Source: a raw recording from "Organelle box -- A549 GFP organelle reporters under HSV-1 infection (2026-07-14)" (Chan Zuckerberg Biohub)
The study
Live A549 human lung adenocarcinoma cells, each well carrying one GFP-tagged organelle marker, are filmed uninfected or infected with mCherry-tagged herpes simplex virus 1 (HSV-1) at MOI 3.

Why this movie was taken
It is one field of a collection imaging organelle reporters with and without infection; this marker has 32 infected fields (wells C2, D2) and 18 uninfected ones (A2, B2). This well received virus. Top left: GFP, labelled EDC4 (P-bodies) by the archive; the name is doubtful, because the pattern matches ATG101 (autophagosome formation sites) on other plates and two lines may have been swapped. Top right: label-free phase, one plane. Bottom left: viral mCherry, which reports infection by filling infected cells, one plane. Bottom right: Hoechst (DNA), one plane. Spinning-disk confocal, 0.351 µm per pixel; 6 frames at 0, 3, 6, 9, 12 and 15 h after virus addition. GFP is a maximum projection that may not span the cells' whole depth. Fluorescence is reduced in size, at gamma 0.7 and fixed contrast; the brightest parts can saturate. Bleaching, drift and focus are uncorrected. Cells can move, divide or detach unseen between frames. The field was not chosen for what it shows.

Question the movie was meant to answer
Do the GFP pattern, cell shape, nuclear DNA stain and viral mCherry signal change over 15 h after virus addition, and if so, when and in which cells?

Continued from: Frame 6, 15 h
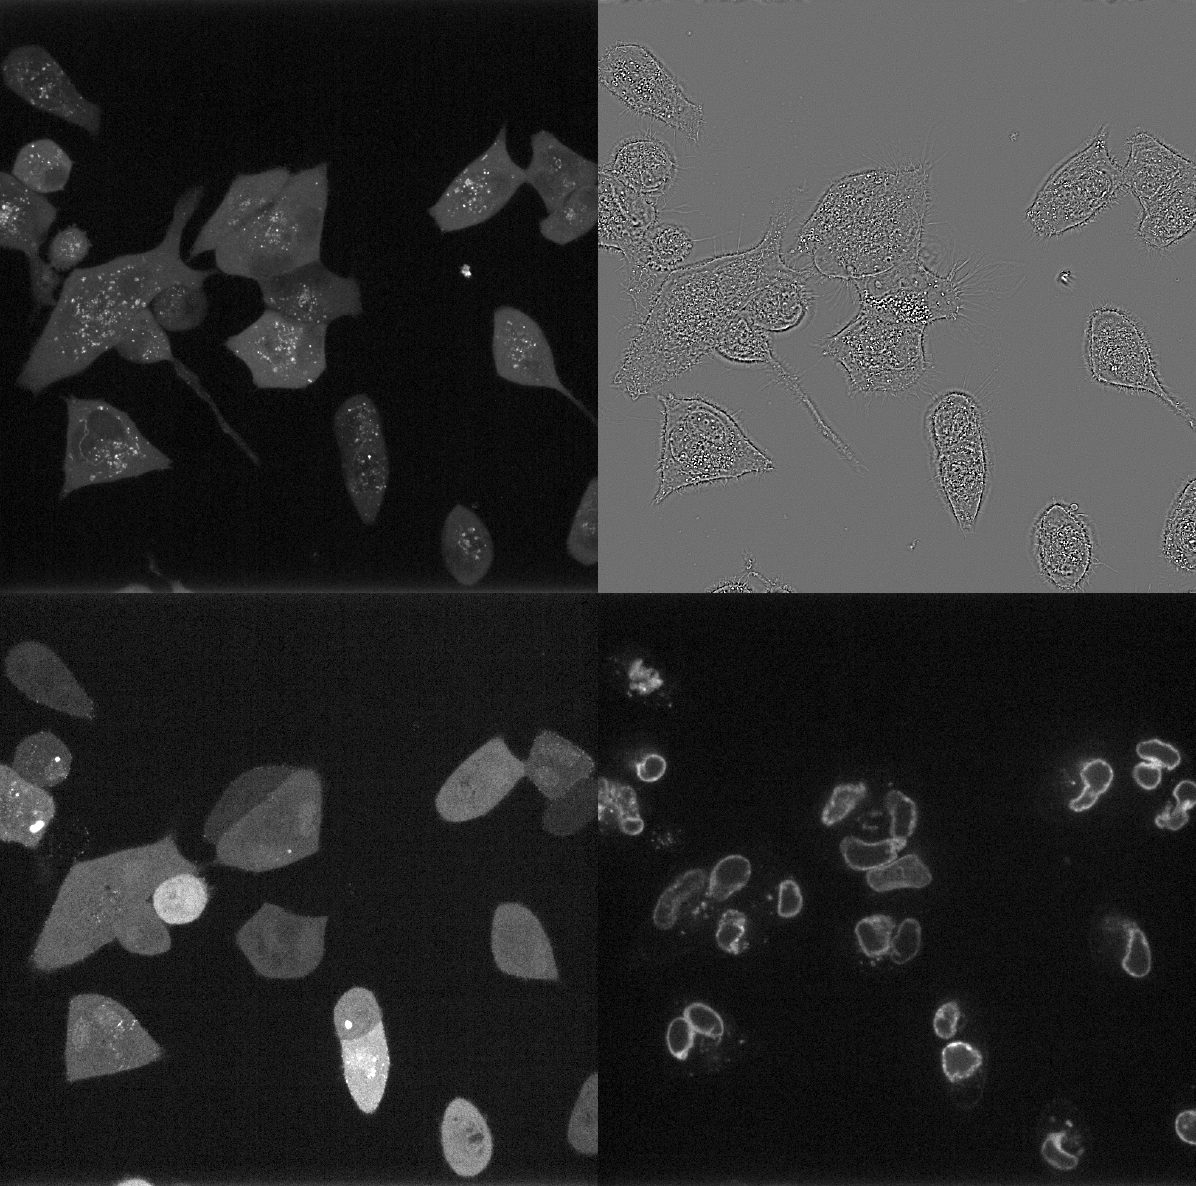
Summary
HSV-1 takes over cells that share a dish but not a schedule. At 0 h the A549 cells are mostly spread and joined, lack mCherry, and carry the GFP-tagged protein as cytoplasmic puncta plus a diffuse pool. Viral expression appears in one cell by 3 h, is clear in three by 6 h, covers about half of the cell area by 9 h and nearly all by 12–15 h. Retraction runs ahead of it: cell cover falls from 43% of the field at 0 h to 38% at 3 h and 26% at 6 h, when the island has already split and most cells lack detectable mCherry. Uninfected cells in parallel fields instead spread and divide. Rounding is partly reversible: the binucleate cell is round at 6–9 h and triangular at 15 h. Nuclei lose their filled Hoechst pattern, most clearly by 9 h, leaving rims around dim interiors. Replication compartments displacing host chromatin probably explain this, as in other HSV-1 work (PMC6832731), but they are not labelled. The tagged assemblies survive, with some coarser puncta and, at 9–15 h, threads in several cells. One fibre-fringed cell remains mCherry-negative, as does a small body with no visible nucleus.

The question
Largely answered, except for the marker. mCherry clearly changes: absent at 0 h, faint in one cell at 3 h, widespread at 9 h, nearly universal by 15 h. Hoechst rims become common at 9–15 h; two uninfected fields keep filled nuclei throughout, so this goes with infection. Two cells link it to reporter onset: the spindle's partner, even and negative at 9 h, patchy and positive at 12 h; and the round left-edge cell, filled and negative at 9 h, rimmed and positive at 15 h. Shape changes from 3 h, and the opposite trend in uninfected fields ties it to the infected wells, although it precedes detectable mCherry; its timing varies, since one field of another infected well held its cover until after 3 h. GFP puncta persist. The diffuse GFP signal falls about 40% here and in a second field of this well, against 13–18% in uninfected fields and a similar 13% in the other infected well, so an infection effect on it is unproven. Threads occur in both positive and negative cells. Marker identity remains unresolved.

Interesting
First, the fibre-fringed cell stays mCherry-negative at 15 h among positive neighbours, and the spindle's partner turns on between 9 and 12 h. They may have received less virus, restricted it, or, for the partner, caught it from its neighbour. The delay is certain, the cause is not. Stain ICP4 and viral genomes, and block spread with neutralising antibody or acyclovir.

Second, dark nuclear gaps in GFP, sharp at 0–3 h, fade by 6 h, even in the large island cell before its mCherry is detectable, while uninfected cells keep them. The protein may enter nuclei, or thicker cells may place cytoplasm over them in projection. The gaps return as the binucleate cell flattens at 12–15 h, which favours the latter; full z-stacks with a nuclear-envelope marker would decide.

Third, left-edge mCherry granules give way to larger bodies between 9 and 15 h, the spindle cell has discrete bodies from 9 h, and two late-starting cells hold one large body soon after turning on. Fusion, aggregation, lysosomal storage or uptake from neighbours could explain this; none was seen happening. Image every few minutes with Golgi and lysosome markers.

